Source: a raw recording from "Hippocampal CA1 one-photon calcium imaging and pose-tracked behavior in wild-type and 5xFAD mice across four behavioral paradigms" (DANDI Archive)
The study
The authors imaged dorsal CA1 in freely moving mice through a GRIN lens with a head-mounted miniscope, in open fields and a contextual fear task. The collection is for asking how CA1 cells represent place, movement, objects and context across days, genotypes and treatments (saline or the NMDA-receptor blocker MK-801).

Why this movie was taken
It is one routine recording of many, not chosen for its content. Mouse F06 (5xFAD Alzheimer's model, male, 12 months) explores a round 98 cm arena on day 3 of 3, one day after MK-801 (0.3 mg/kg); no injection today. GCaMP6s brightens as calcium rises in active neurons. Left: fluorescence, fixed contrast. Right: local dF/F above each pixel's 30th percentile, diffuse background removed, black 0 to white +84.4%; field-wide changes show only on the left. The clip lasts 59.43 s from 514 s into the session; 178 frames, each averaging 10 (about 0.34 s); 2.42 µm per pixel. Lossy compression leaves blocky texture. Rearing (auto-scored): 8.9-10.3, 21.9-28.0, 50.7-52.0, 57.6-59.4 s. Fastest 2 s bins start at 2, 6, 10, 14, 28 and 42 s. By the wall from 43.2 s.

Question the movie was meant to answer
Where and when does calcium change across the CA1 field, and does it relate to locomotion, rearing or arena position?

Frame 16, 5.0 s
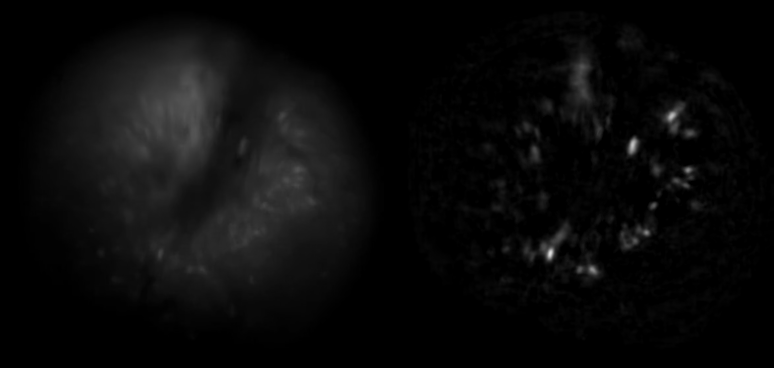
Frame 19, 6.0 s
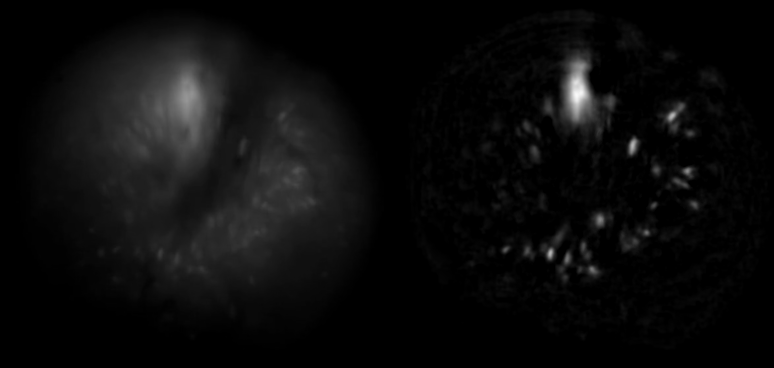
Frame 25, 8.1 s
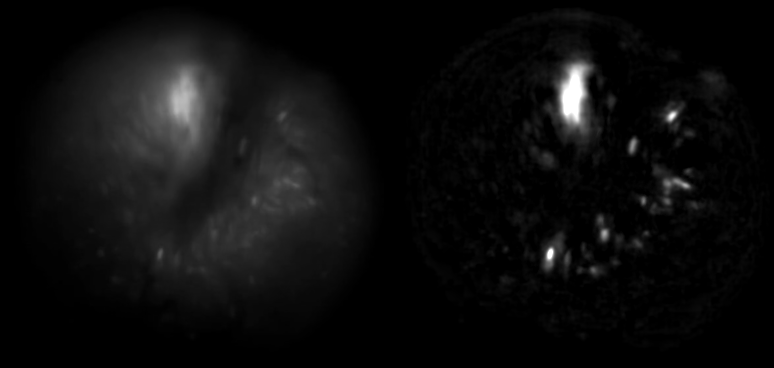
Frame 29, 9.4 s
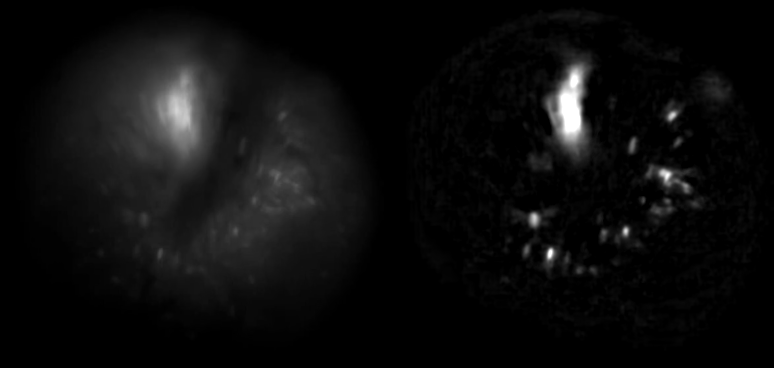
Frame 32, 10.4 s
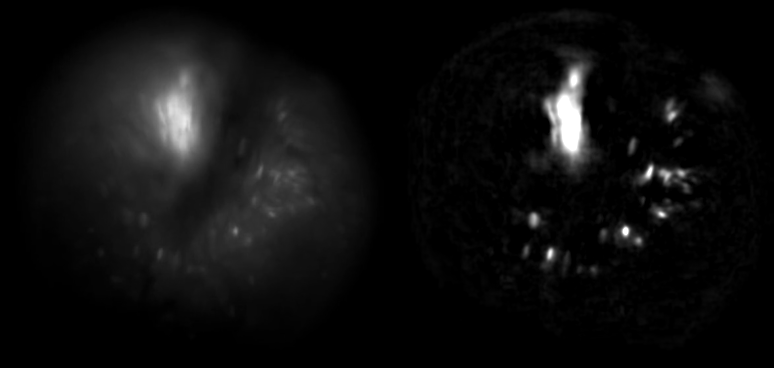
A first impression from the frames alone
Two surges use partly overlapping tissue but have different kinetics and shape. Seen: both are large elongated zones on the same side. The first builds over about five seconds, extends toward the lower end and breaks into strands. The second starts about 48 s later, closer to the band and lower end, and reaches a plateau in about three seconds. The summary adds a day-1 surge with nearly the second one's outline, which these frames cannot show. Inference: one vulnerable patch may be entered by different routes. Alternatively, two generators, such as one more glial and one more neuronal, may lie side by side.

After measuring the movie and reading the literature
Two calcium surges start at different nearby spots
In one Alzheimer's-model mouse, two large calcium surges 49 seconds apart began about 110 micrometres from each other and shared about a third of their area, and the first built up more slowly because it filled its area in two steps.

First, what went against the idea. Surges 1 and 2 share about a third of their areas, but random placement within the brightly labelled tissue gives the same overlap or more (p = 0.37-0.76). So 'one vulnerable patch' is not shown for surge 1. Cause could not be tested: there is no histology, cell marker or electrical recording, and only 3 surges in 1 mouse.

What is seen is clear. Both surges are large in the raw fluorescence, the image does not shift and surrounding tissue hardly changes. The first rises in 4.75 s and the second, 48.8 s later, in 2.0 s. The second is lower, tilted and nearer the band. Their ignition points are about 110 µm apart at all nine smoothing and threshold settings.

The first is slow mainly because it fills in two steps. It ignites at its upper end, stalls near 8,000 square micrometres, then doubles as a lower part joins almost 4 s later. Its upper part alone rises in 1.96 s, like surge 2 as a whole (2.07 s). In shared pixels the measures disagree: amplitude over slope is 1.9 s versus 2.6 s, 10-90% is 4.05 s versus 2.68 s, and in unsaturated pixels 4.30 s versus 4.12 s. Slower calcium in the same tissue is therefore not established, and neither is equality. Clipping and light scatter affect these numbers.

The day-1 surge is real, and reuses surge 2's territory (IoU 0.71-0.75), beyond chance even in bright tissue (p = 0.002-0.0025). It starts about 40-50 µm from surge 2's origin. Day 1 precedes MK-801, so the drug is not required. The same detector finds no such event in 4 of 4 other mice, two 5xFAD and two wild type, one minute each. That says nothing about genotype.

The likeliest cause is ordinary: high-titre viral indicator delivery to CA1 produces confined, plateau-like waves 200-300 µm wide (PMC11265795). Titre matches, and the surges sit in bright tissue. Against it, the apparent spread of about 30 and 100 µm/s exceeds the published 5-25 µm/s, and promoter and serotype differ. Focal epileptiform activity remains possible; averaging over 0.34 s would hide its rhythm. A glial-plus-neuronal pair has no direct support but is not excluded. The record mentions no surges, and no source paper was found.

What is left as new is the comparison of origins, territory and filling between surges. Mapping all of F06's full sessions would show whether origins cluster and territories repeat.

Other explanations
1. Two side-by-side generators: the purely spatial version (neighbouring patches with separate triggers) is not excluded. For: distinct origins; surge 1's overlap with either other surge is at chance in bright tissue; its residual strands do not match day 1 (r -0.11, within shift null). Against: the day-1 zone covers 59% of surge 1 and 99% of surge 2. This is compatible with the microwave cause. The glial-plus-neuronal version: about 10%; CAG can express in glia (established knowledge), but no cell-type marker exists and the upper part of surge 1 rises as fast as surge 2 (1.96 vs 2.07 s).

2. Focal epileptiform events: about 20%. For: 12-month 5xFAD; variable recruitment is plausible (inference). Against: 0 of 2 other 5xFAD mice show it. 0 of 2 wild types do too, so genotype is untested. No rhythm is visible, but 0.34 s averaging would hide one.

3. Local spreading depolarization: about 5%. Against: confined to 0.02-0.03 mm², surge 1 half-fallen 2.4 s after peak, opposite bank still active.

4. Motion, focus or processing artefact: under 3%. Zero shift; dF/F up to 4.4 in the raw panel.

5. Ordinary dense behavioural activity: under 5%. Surge 1 starts in the centre around running, surge 2 near-still at the wall, day 1 during slow movement in the centre. Three events cannot test behaviour.

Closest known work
Nearest: PMC11265795 (opened), eLife 2024, aberrant hippocampal Ca2+ microwaves after AAV indicator expression. Same: CA1, GCaMP6s, about 1x10^13 vg/mL, confined plateau-like waves 200-300 µm wide, also in APP/PS1 mice. Different: synapsin promoter, two-photon, 5-25 µm/s. Left as new: ignition point, shared area and stepwise filling compared between successive surges and days, which I did not find in the passages read.
PMC12405281 (opened by keyword): one-photon CA1 imaging in 5xFAD; passages returned describe no focal surges.
PMC10998915 (abstract only): GCaMP6s virus in dentate gyrus induces seizures.
PMC5550430 (abstract only): drug-induced focal cortical seizures start as standing waves.

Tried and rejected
- 'One patch for all three surges' tested by random placement within bright tissue: supported for surge 2 and day 1, not for surge 1.
- 'Same local rise in shared pixels': measures disagree, so dropped as a claim.
- dF/F>0.5 blob detector without field correction fired on whole-field brightening in other mice; the field-normalised one finds both known positives.
- Residual strand matching between surges: within the shift null for all three pairs, so no claim about the same cells.
- Day-1 plane-fit speed (R2 0.25-0.47): no single direction claimed.
- Projection, averaging or excerpting: ignition maps come from single frames, each averaging 10 raw frames (0.34 s). That cannot separate origins by 110 µm or make a 4 s step, but hides fast rhythm or spread. One-photon scatter enlarges outlines and overlap, and raw-ceiling clipping distorts surge 2. The excerpt is about 1 of 12 minutes and cuts off surge 2's decay, so decays cannot be compared.
- Not runnable here: full sessions of F06, histology, LFP.

